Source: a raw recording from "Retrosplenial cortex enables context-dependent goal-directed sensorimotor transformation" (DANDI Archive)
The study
Thirsty head-fixed mice learn to lick for water within 1 s of a 3 ms deflection of one whisker, but only in one of two background noises, alternating every 20 trials; licking after a 10 ms tone is always rewarded. The study asks how context changes the flow of cortical activity from sensation to movement.

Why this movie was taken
One of many sessions, not chosen for its content; a control with GFP (line inferred), whose changes reflect blood, movement or stray light, not calcium. One panel: awake left dorsal cortex through the cleared skull, widefield, no single cells. Anterior right, lateral up, midline along the bottom; top right corner is outside the brain and can flicker with movement. Grey: dF/F minus each pixel's 25th percentile, -2.8% (black) to +4.8% (white); no haemodynamic, motion or bleaching correction. 0-29.85 s, 200 frames, 15 raw frames averaged each (0.15 s), smoothed, enlarged 2x; 27.8 µm pixels. Events: 2.9 s whisker, pink noise (rewarded), lick ~3.4 s, water; 12.4 s no stimulus, lick ~13.0 s, no water; 20.0 s whisker, brown noise (unrewarded), lick ~20.5 s, no water; 27.1 s no stimulus, no lick. Other movements are not listed. Approximate atlas positions (x from left, y from top, %): whisker S1 (36,42), tongue/jaw M1 (74,52), whisker M1/M2 (70,81), retrosplenial (43,90).

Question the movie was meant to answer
Without a calcium sensor, does brightness change around stimuli or licks, and if so where and when?

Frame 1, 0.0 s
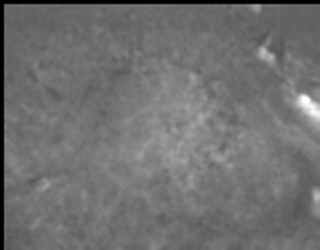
The dorsal cortex of this mouse carries GFP, which does not sense calcium, so spiking cannot change its fluorescence directly. Blood can. Haemoglobin absorbs both the light that excites GFP and the light it emits, so a region filling with blood should darken and one losing blood should brighten. In awake cortex generally, active neurons and astrocytes signal to arterioles, which dilate within about a second, and flow peaks a second or more later; arousal and movement also shift blood volume over wide areas. Normally a whisker deflection excites barrel cortex through brainstem and thalamus, then whisker motor cortex, while licking engages tongue and jaw motor cortex. The experiment asks how much brightness change these events produce through blood and movement alone.

At 0.0 s, 2.9 s before the first deflection, the cortex sits close to its low-percentile baseline. The tissue between whisker S1 and tongue/jaw M1 is slightly brighter than its surroundings, probably because it holds a little less blood than in its darker moments. Thin paired light and dark streaks probably mark surface vessels slightly shifted or changed in calibre. The intense patches along the anterolateral margin lie at the brain's edge, where movement or stray light explains them better than cortical physiology.

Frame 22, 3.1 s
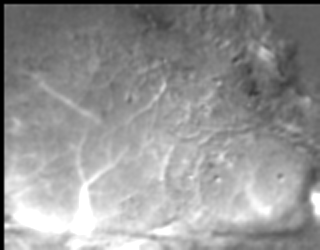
The mouse has probably begun to move its body, shifting the brain and its surface veins within about 0.2 s of the whisker deflection and before the detected lick. The cortex was not quite quiet beforehand: near 1.7 s, barrel and sensorimotor cortex brightened together by up to 2% within half a second and faded again, without paired edges or a listed event, probably a spontaneous loss of blood. By 3.1 s the medial cortex has brightened far more, most of all posteriorly near retrosplenial cortex, while the anterolateral margin has darkened and lost its most intense patch.

A branching vessel, probably a vein draining toward the midline sinus, shines along its length, as expected if it held less blood. Pressure or brain displacement could squeeze such veins quickly; in other mice even small movements raise intracranial pressure (PMC8802326). Paired light and dark edges over frontal cortex support displacement, so stray or redistributed light may contribute.

Whisker S1 is not the focus: it rises by less than 1%, less than in the earlier spontaneous fluctuation, and functional hyperaemia would be slower and would darken tissue. The deflection may have triggered this movement, but the brightening does not report spiking.

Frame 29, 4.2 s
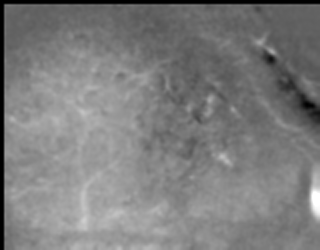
The brain, or the whole head, probably stays displaced through the lick and then springs back, ending the movement that began just after the deflection. The broad medial brightening eases at about 3.5 s, then rises again from 3.6 s, just after the detected lick at about 3.4 s, to a second peak near 3.8 s. Frontal paired edges and the dark anterolateral strip also reach their maximum at 3.8-3.9 s, so the second rise may accompany licking or stronger body movement. Between 4.1 and 4.2 s the paired edges nearly vanish and medial brightness drops by more than a third, while the strip persists in weaker form.

Such an abrupt, shared reversal fits a mechanical return better than arteriolar relaxation. The vein's trunk stays faintly bright, so some venous emptying may remain.

Whisker S1 and posterolateral cortex follow a different course, brightening through the lick to about 2.3% near 4.1 s, when medial cortex is already fading. This later brightening probably reflects a temporary loss of blood there, although displacement overlaps it. By 4.2 s the tissue between whisker S1 and tongue/jaw M1 is darker than its surroundings and may be gaining blood, 1.3 s after the deflection.

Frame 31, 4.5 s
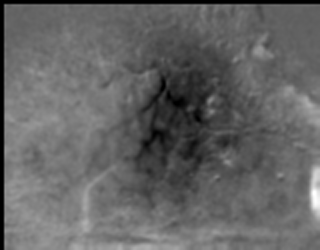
Arterioles in the sensorimotor cortex between whisker S1 and tongue/jaw M1 are probably dilating, filling this tissue with blood about 1.6 s after the deflection and 1.1 s after the detected lick. The faint darkening at 4.2 s deepens steadily through 4.3 s, and by 4.5 s a branching tree of vessels stands out darkest within a darker patch of tissue. The branches darken in place, mostly without bright partners, which favours widening over sideways displacement. Their course, from lateral trunks toward the midline, suggests pial branches of the middle cerebral artery, though the movie cannot prove this. The posterior medial vein stays bright, so this is not a uniform venous filling.

This supports the earlier suggestion of blood gain. The patch lies anterior to whisker S1 and covers both tongue/jaw S1 and the area where limb cortex would be, so licking and body movement may both drive it more than the whisker input. The dark anterolateral strip vanishes within 0.15 s, while new fine paired edges laterally and along the midline show that some brain movement continues.

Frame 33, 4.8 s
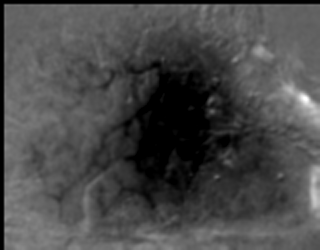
Blood is now filling the tissue between the pial branches as well as the branches themselves, so hyperaemia in this sensorimotor territory is still building 1.9 s after the deflection and 1.4 s after the detected lick. The vessel tree darkens and broadens by 4.7 s; by 4.8 s the gaps have largely merged into one patch at the display floor, so a loss of at least 2.8% hides its true depth and any inner focus. Penetrating arterioles and capillaries probably add to the widening pial arteries.

Thinner branches also darken posteriorly past whisker S1 and medially toward retrosplenial cortex. In other cortex, dilation spreads along arterial endothelium, which could recruit them here. Whisker S1 borders the patch rather than centring it, still favouring movement or arousal over whisker input alone. The posterior medial vein remains relatively bright, arguing against uniform dimming. The anterolateral margin brightens at the brain's edge, probably from movement or stray light.

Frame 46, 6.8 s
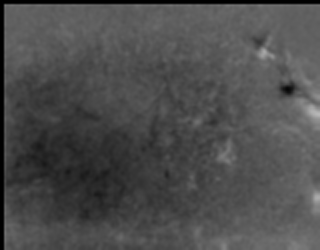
The pial arteries are probably narrowing again, so the sensorimotor hyperaemia peaks and then drains over this interval. Blood still builds to about 5.2 s, 2.3 s after the deflection and 1.8 s after the lick, when the patch at the display floor is widest. The tissue between the branches clears first, so the arterial tree stands out again by 5.7 s, thins through 6.5 s and is almost gone by 6.8 s. Vessels fading in place support the dilation reading, and a rise and fall within about 2.5 s suits arteries better than slowly emptying veins.

The posterior medial vein loses its brightness by 5.3 s as the fine paired edges largely disappear, so that brightness probably owed much to movement.

Posterior cortex behind and medial to whisker S1 keeps thin dark branches and loops until about 6.5 s, continuous with the arterial tree. From 6.2 s the tissue around them darkens diffusely, reaching about 2% below baseline near 6.6 s as the loops fade. This is probably a later, somewhat weaker blood gain, supplied through these posterior arteries, perhaps prolonged by arousal or by downstream capillary and venous filling.

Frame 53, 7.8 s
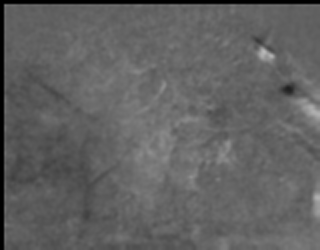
Blood is probably leaving the posterior capillary bed while veins downstream still hold the surplus, so the hyperaemia is ending as venous drainage. The posterior darkening holds until about 7.0 s, then clears mainly between 7.2 and 7.5 s and is weak by 7.8 s. As the tissue clears, a forked vessel stands out dark from 7.0 s, its trunk running toward the midline near retrosplenial cortex, and a long oblique branch emerges posterolaterally. Veins stretch passively and empty slowly, which suits vessels that outlast their tissue. This favours downstream filling over the fresh, arousal-driven blood gain considered earlier, though it cannot exclude it.

In the sensorimotor territory, tissue rises slightly above its low-percentile baseline and a thin curved branch turns from dark to bright by 7.2 s. An artery narrowing beyond its baseline calibre could do this, but a small displacement could too. No listed event falls here, so this looks like late recovery, nearly 5 s after the deflection.

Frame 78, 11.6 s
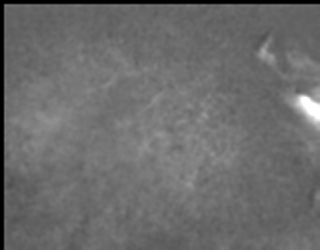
The cortex has largely settled back to its resting blood volume, but the mouse probably keeps making small movements before the no-stimulus trial at 12.4 s. The posterior vessel's forked branch is gone by 8.4 s and its trunk by 9.0 s, while the posterior tissue recovers and, laterally, stays slightly brighter, probably holding a little less blood.

Weak blood-volume changes continue without a listed event. Sensorimotor cortex and the tissue around whisker S1 darken by more than 1% from 9.0 s to about 9.8 s and recover by 10.4 s, when the posterior trunk briefly darkens again. In other awake mice, arterioles dilate and constrict spontaneously and with small fidgets, which could explain this. The trunk's return means its earlier darkening cannot be attributed to venous drainage alone.

Two small brain displacements stand out, near 8.1 s and more clearly at 10.5-10.8 s. In both, paired edges appear over frontal cortex and then reverse polarity, while the anterolateral margin brightens. Neither is followed within a second by a dark arterial tree, so small movements need not cause strong hyperaemia. At other times the margin brightens alone, so a changed face or jaw position, or stray light, is likelier there than blood.

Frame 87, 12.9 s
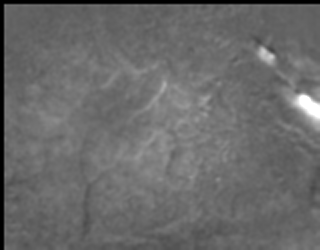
The mouse has probably begun to shift its posture before this no-stimulus trial, moving the brain slightly. Fine paired edges gather over frontal cortex and along the anterolateral margin from about 12.0 s and are clear by 12.3 s, before the detected lick at about 13.0 s. Up to 12.9 s there is no broad medial brightening like that at 3.1 s, so the movement so far is smaller or different.

Vessels change too. The thin curved branch anterior to whisker S1 brightens from 11.7 s and stays bright, joined by a more medial branch by 12.3 s. With little dark partner, these could be pial arteries narrowing, but displacement could explain them equally well. The posterior trunk darkens sharply by 12.6 s while the posterior medial tissue dims briefly, probably a small venous filling or a shift of the vein.

Whisker S1 and its surroundings also darken faintly from 12.0 s, easing by 12.9 s. With no deflection, this cannot be touch-evoked.

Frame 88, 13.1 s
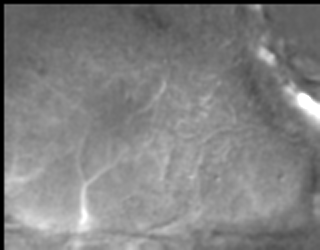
A sudden movement around the detected lick (about 13.0 s) has probably squeezed blood out of the posterior medial veins. Within about 0.2 s the forked vessel near retrosplenial cortex flips from dark to bright along its trunk and both branches, and a second vessel behind it does the same. Branches running in different directions brighten in place with little dark partner, which favours lost blood over simple displacement. Raised intracranial pressure could do this quickly.

The medial cortex brightens most, from retrosplenial to frontal areas, while the strip beside the anterolateral margin darkens, resembling 3.1 s. Because no whisker was deflected, this pattern needs no touch input and fits licking or accompanying body movement, though tilt or stray light may contribute. Whisker S1 stays comparatively dim, and the change is too fast for arteriolar dilation.

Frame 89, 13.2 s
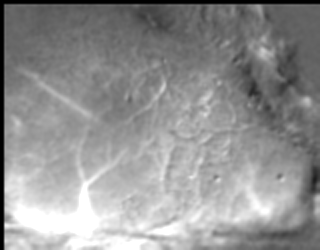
The mouse's movement is probably at its strongest so far in this trial, emptying more of the posterior venous tree and displacing the brain about 0.2 s after the detected lick. Brightening spreads from the forked vessel's trunk into the tissue along the midline near retrosplenial cortex, passing the +4.8% display ceiling and hiding its true peak. The long oblique posterolateral branch now brightens in place along its length. That branch and the fork were the vessels that stayed dark late, at 7.8 s, so their joint reversal supports a shared, easily compressed venous compartment.

Displacement clearly contributes: small spots over frontal cortex gain paired light and dark edges, and the anterolateral margin loses its intense patch and becomes mottled and dark, as at 3.1 s. A separate frontal medial focus also brightens, from vessels, tilt or stray light. This response repeats the first trial's pattern without whisker deflection or water, so neither is needed to produce it.

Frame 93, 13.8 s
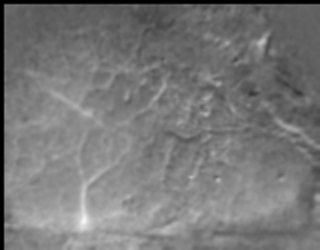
The brain probably springs back toward its resting position about 0.8 s after the lick, while the posterior veins refill more slowly. Brightness along the retrosplenial midline and in the frontal medial focus already eases from 13.3 s. The paired edges on frontal spots and the darkness at the anterolateral margin, however, strengthen until 13.5-13.7 s and then weaken sharply within one 0.15 s step. Displacement therefore peaks later than the medial brightening, which is not simply its copy; early venous emptying by a pressure pulse could explain that lead, though tilt could too.

At 13.8 s the forked vessel and the oblique branch still shine against nearly recovered tissue, which suits veins still short of blood, but some displacement remains.

Around whisker S1, a mesh of fine branches shows bright and dark partners from 13.5 s, so displacement explains it best. The tissue between them only falls back to its brightness just before the lick, then starts to rise by 13.8 s, so no blood gain is established there, and no dark arterial tree has appeared.

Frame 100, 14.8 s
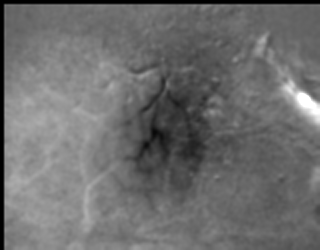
Arterioles in the sensorimotor cortex between whisker S1 and tongue/jaw M1 are probably dilating, in the same territory as in the first trial, while cortex behind and lateral to it temporarily loses blood. Sensorimotor tissue darkens faintly from 14.0-14.1 s, about 1 s after the abrupt movement, and its branches darken steadily from 14.4 s; by 14.8 s a dark tree stands out, 1.8 s after the lick. With no whisker deflection or water, neither is needed, which favours movement or arousal as the driver.

Over the same period whisker S1 and posterolateral cortex brighten to more than 2%, peaking at 14.4-14.6 s, before they dim. The first trial showed the same order at 4.1 s. Arterial narrowing or blood diverted toward the dilating territory could explain it, but the movie cannot separate these, and these opposite changes argue against uniform dimming.

A second brain displacement overlaps, in the direction opposite to the first. Paired edges peak near 14.6 s, and the forked posterior vein, faded at 14.1 s, brightens again by 14.6-14.7 s; both weaken at 14.8 s. The arterial branches darken before, during and after this return, so displacement alone does not make the tree.

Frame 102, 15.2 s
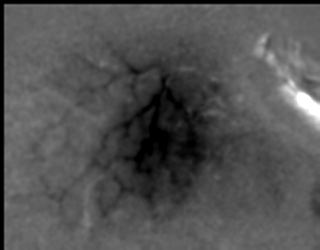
The sensorimotor arterial tree keeps dilating and recruits its distal branches, now about 2.2 s after the lick. Between 14.8 and 15.2 s its trunks darken to the display floor and thicken, and the tissue between them fills more gradually. Frontal paired edges have mostly faded by 15.0 s, yet the tree still deepens, so true dilation, not just unmasking by the brain's return, drives this phase.

By 15.2 s thin dark branches, some joined into loops, extend past whisker S1 into posterior cortex and medially toward retrosplenial cortex. Mouse pial arterioles generally form such anastomosing networks, so dilation may be spreading along their walls, although a shared arousal signal could recruit them too. The forked vessel's trunk remains faintly bright beside these dark branches, supporting its identity as a vein.

Posterior tissue also loses its diffuse brightness, probably through blood refilling and the end of displacement. Whisker S1 still lies at the patch's edge, with no deflection to explain it.

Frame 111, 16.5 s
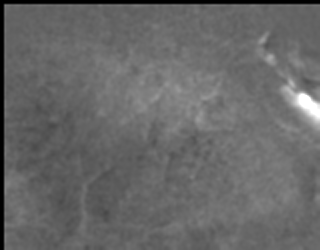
The sensorimotor arteries are now probably narrowing, while the dilation peaks slightly later in their distal branches. The anterior trunks, darkest near 15.0-15.2 s, are already fading, yet the thin branches and loops behind and medial to whisker S1 stand out most near 15.5 s, 2.5 s after the lick. This lag of a few tenths of a second suits dilation travelling outward along the arterial network, although a slower local response could also explain it.

By 15.9 s most branches have thinned sharply, leaving diffusely darker posterior tissue until about 16.2 s, probably capillaries and small vessels still holding extra blood. This follows the first trial's sequence, in which a visible network of posterior branches also preceded the diffuse darkening, so that phase probably includes arterial supply as well as venous drainage.

Between 16.2 and 16.5 s the cortex brightens abruptly, the lateral sensorimotor tissue rises above baseline and the forked vein shines again. Arterial narrowing may contribute, but this speed and the vein's brightening suggest added brain movement or venous emptying, without a listed event.

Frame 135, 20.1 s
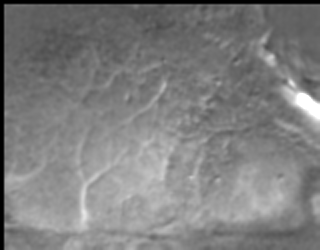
The mouse has probably begun another abrupt movement by 20.1 s, about 0.1-0.2 s after the unrewarded deflection and before the detected lick at about 20.5 s. The forked posterior vein, its side branches and the medial cortex brighten, probably as blood is squeezed out, while lateral tissue dims. Paired edges over frontal cortex and along the midline show brain displacement. This repeats the pattern in both earlier trials, though the anterolateral margin stays bright. Until about 20.0 s the brain is almost still, so the deflection may have triggered the movement.

A smaller version came earlier without a listed stimulus or lick. At 16.7 s the fork and medial cortex brightened and paired edges formed, reversing by 16.8-17.0 s, probably a spontaneous movement. About 1 s later, at 17.6-17.9 s, posterolateral and central cortex filled diffusely by up to about 1%, then cleared by 18.3 s, as expected from a brief movement-related hyperaemia. No dark tree formed.

By 19.5 s the sensorimotor cortex and whisker S1 rise broadly above baseline and thin branches brighten without paired edges, suggesting arterial narrowing. This precedes the deflection, so it is spontaneous or late recovery, not touch-evoked.

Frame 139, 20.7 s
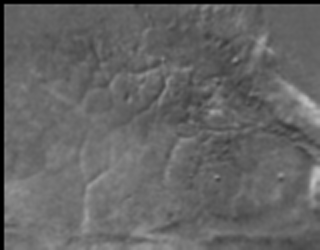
The mouse's movement probably squeezes the posterior veins hardest at 20.3 s, before the detected lick at about 20.5 s, so the lick itself did not start this response. The forked vein's trunk, the retrosplenial midline and a V-shaped frontal medial focus reach the display ceiling, and the long oblique posterolateral branch brightens again. The anterolateral margin then loses its intense patch by 20.4 s, so this trial matches the others there too, only later.

Emptying and displacement now come apart. At 20.6 s the paired edges almost vanish as the brain passes near its reference position, yet the fork, oblique branch and medial tissue remain bright, favouring lost blood over edge shifts, though tilt remains possible. By 20.7 s the edges on the frontal spots return with reversed polarity: the brain has swung the other way, while medial brightness collapses, probably as veins refill.

Branches near whisker S1 darken with bright partners, so this is displacement, not yet dilation.

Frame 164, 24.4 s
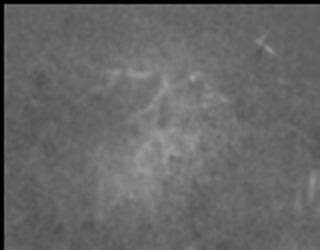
The sensorimotor arteries probably narrow below their resting calibre in this trial, after only a weak dilation. By 21.3 s most paired edges fade and the forked vein dims. Whisker S1 and posterolateral cortex meanwhile brighten to about 1.5% by 21.5 s, the same delayed brightening as in the other lick trials but smaller, then darken by up to 2% and fall slightly below baseline by 22.1-22.2 s, so blood probably refills them.

The arterial tree hardly responds. At 21.6-21.8 s only a small dark patch with a few short branches appears at its medial end, about half a percent below baseline, and it turns diffuse by 22.1 s. Movement like that in the earlier trials therefore does not guarantee strong hyperaemia. A different movement, arousal or prior vascular state could explain this; one trial cannot implicate noise context, and the unrewarded lick at 13.0 s shows that missing water is not enough.

From 22.5 s, branches and then tissue brighten in place without paired edges, peaking near 23.9 s. This slow, tree-shaped rise suits arterial constriction better than displacement. By 24.4 s it eases laterally first, leaving a brighter focus toward retrosplenial cortex, perhaps because distal branches recover later.

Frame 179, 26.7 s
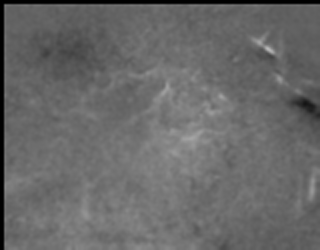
The mouse probably makes a spontaneous movement, squeezing the posterior veins and shifting the brain with no listed stimulus or lick. By 24.9 s the forked vein and medial cortex brighten again, and frontal paired edges peak near 25.2 s, then fade. The pattern is weaker than in the trials, but it shows that movement alone may suffice. The anterolateral margin flips from bright to dark between 25.2 and 25.5 s and stays dark, so the face or head may have settled in a new position.

A different territory then fills with blood. Tissue around whisker S1 darkens by 25.9 s, and by 26.4 s a branchless patch runs from there into posterolateral cortex, while the thin arterial branches lose their brightness. The roughly 1 s delay suits brief hyperaemia, perhaps from whisking, which the movie cannot show. By 26.7 s whisker S1 has mostly recovered, its branches brighten again, and only the posterolateral part stays dark. Darkening centred here therefore needs no deflection.

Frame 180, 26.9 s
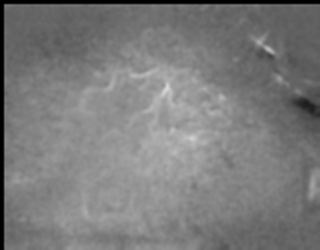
Blood probably leaves the sensorimotor cortex and the tissue around whisker S1 in one rapid, broad step. Between 26.7 and 26.9 s this cortex brightens by more than 1%, so tissue that had filled at 26.4 s now stands above baseline, and the posterolateral patch fades. The hyperaemia there therefore ends after only about a second.

So broad a change within 0.15 s is too fast for arteriolar muscle alone. A small pressure rise that squeezes several vessel types is likelier, and the forked posterior vein faintly outlines itself. Almost the same territory brightened at 1.7 s, also without a listed event. The lateral and midline margins stay darker, so the whole field has not simply brightened, though stray light or tilt cannot be excluded.

Arterial narrowing may still contribute. The branches lateral and anterior to whisker S1 brighten in place, and the inverted-V branch and the long curved branch running posteriorly sharpen with little dark partner, which argues against sideways displacement. This precedes the no-stimulus trial at 27.1 s, so that trial did not cause it.

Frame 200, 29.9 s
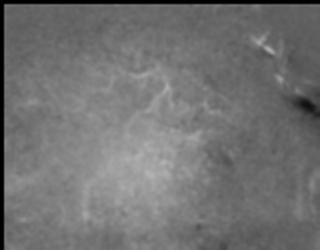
The sensorimotor cortex probably stays slightly short of blood through the no-stimulus trial at 27.1 s, which also had no lick. The inverted-V and lateral arterial branches remain bright for 3 s, waxing and waning slightly, which suits mild sustained constriction. The forked posterior vein also stays faintly bright along its trunk and anterior branch to the end, so arteries and vein do not separate here. Less blood reaching the vein could explain that, but so could a new resting position of the brain, because the anterolateral margin has stayed dark since 25.5 s.

Tissue medial to these branches brightens by 27.9-28.4 s and stays bright, probably holding less blood downstream, in the same area as the focus at 24.4 s. Frontal cortex dims gradually, perhaps regaining a little blood.

No abrupt medial brightening, anterolateral flip or dark arterial tree appears. Trial timing alone therefore did not produce them here, which fits movement, with or without licking, as their driver. Across this movie, brightness changes by several percent without a calcium sensor: fast changes around movement, before or near licks, then in two trials darkening 1-2.6 s after the lick.

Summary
Blood and movement probably shape this cortex's GFP signal: haemoglobin absorbs light, so filling darkens tissue and emptying brightens it. Around the lick trials, medial cortex brightened abruptly (3.1, 13.1-13.2 and 20.1-20.3 s), most strongly near retrosplenial cortex. Paired edges show brain displacement, while a forked posterior vessel, probably a vein, brightened along branches running in different directions, suggesting that movement squeezed blood out. Whisker S1 and posterolateral cortex brightened about 1 s later (4.1, 14.5 and 21.5 s).

After two licks, a dark arterial tree appeared between whisker S1 and tongue/jaw M1 (4.5-5.2 and 14.8-15.2 s), probably through arteriolar dilation. Tissue between its branches darkened, then cleared within seconds, while posterior cortex darkened diffusely later (6.2-7.0 and 15.6-16.2 s). After the third lick only a faint patch with short branches appeared (21.6-22.1 s), and the tree then brightened to about 23.9 s, suggesting constriction. Weaker, unlisted movements near 16.7 and 25 s each preceded brief diffuse darkening about 1 s later. Branches stayed bright to the end, through a no-stimulus trial without a lick.

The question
Yes: brightness changes by several percent without a calcium sensor. The movie shows this clearly, but answers only partly what triggers it. Fast medial brightening and anterolateral darkening occur around licks (3.1, 13.1-13.2, 20.1-20.4 s), starting about 0.1-0.2 s after the deflection and before the lick in both whisker trials. Slow sensorimotor darkening follows two licks by about 1-2.6 s (4.5-5.2, 14.8-15.6 s) and includes tongue/jaw S1, so licking and body movement are both candidates. The 13 s trial shows that neither deflection nor water is needed; the quiet 27.1 s trial lacks both responses. In a recording from another control mouse, three deflections without licks gave no such medial step. Whisker S1 is never a clear touch-locked focus; it brightened more spontaneously at 1.7 s than just after the first deflection. Unlisted movement, display clipping and single trials prevent separating whisker, lick, body movement and context, or attributing every change to blood.

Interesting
1. The forked vessel brightens with movement, including near 16.7 and 24.9 s without a listed event. Pressure may empty compressible veins near the midline; small movements raise intracranial pressure in other mice (PMC8802326). I am moderately confident about emptying, less so about pressure; tilt could contribute. Two-photon vessel diameter with intracranial pressure and abdominal muscle recordings would test this.

2. In the second lick trial, darkening peaks in the arterial trunks a few tenths of a second before the posterior loops (15.0-15.5 s). Dilation may spread along arterial walls, or each region may respond at its own pace. I am fairly confident of dilation, but not of conduction. Isosbestic reflectance imaging with body video, then focal endothelial disruption, could separate these.

3. The third lick trial gave weak darkening, then tree-shaped brightening (22.5-23.9 s), which returned at 26.9-29.9 s. Arterial tone may depend on arousal or previous dilation. I am moderately confident of constriction at 22.5-23.9 s, less so at the end, when the vein is also bright; the cause is a guess. Arterial diameter, pupil and noradrenaline recordings across many trials, followed by noradrenergic blockade, would test it.

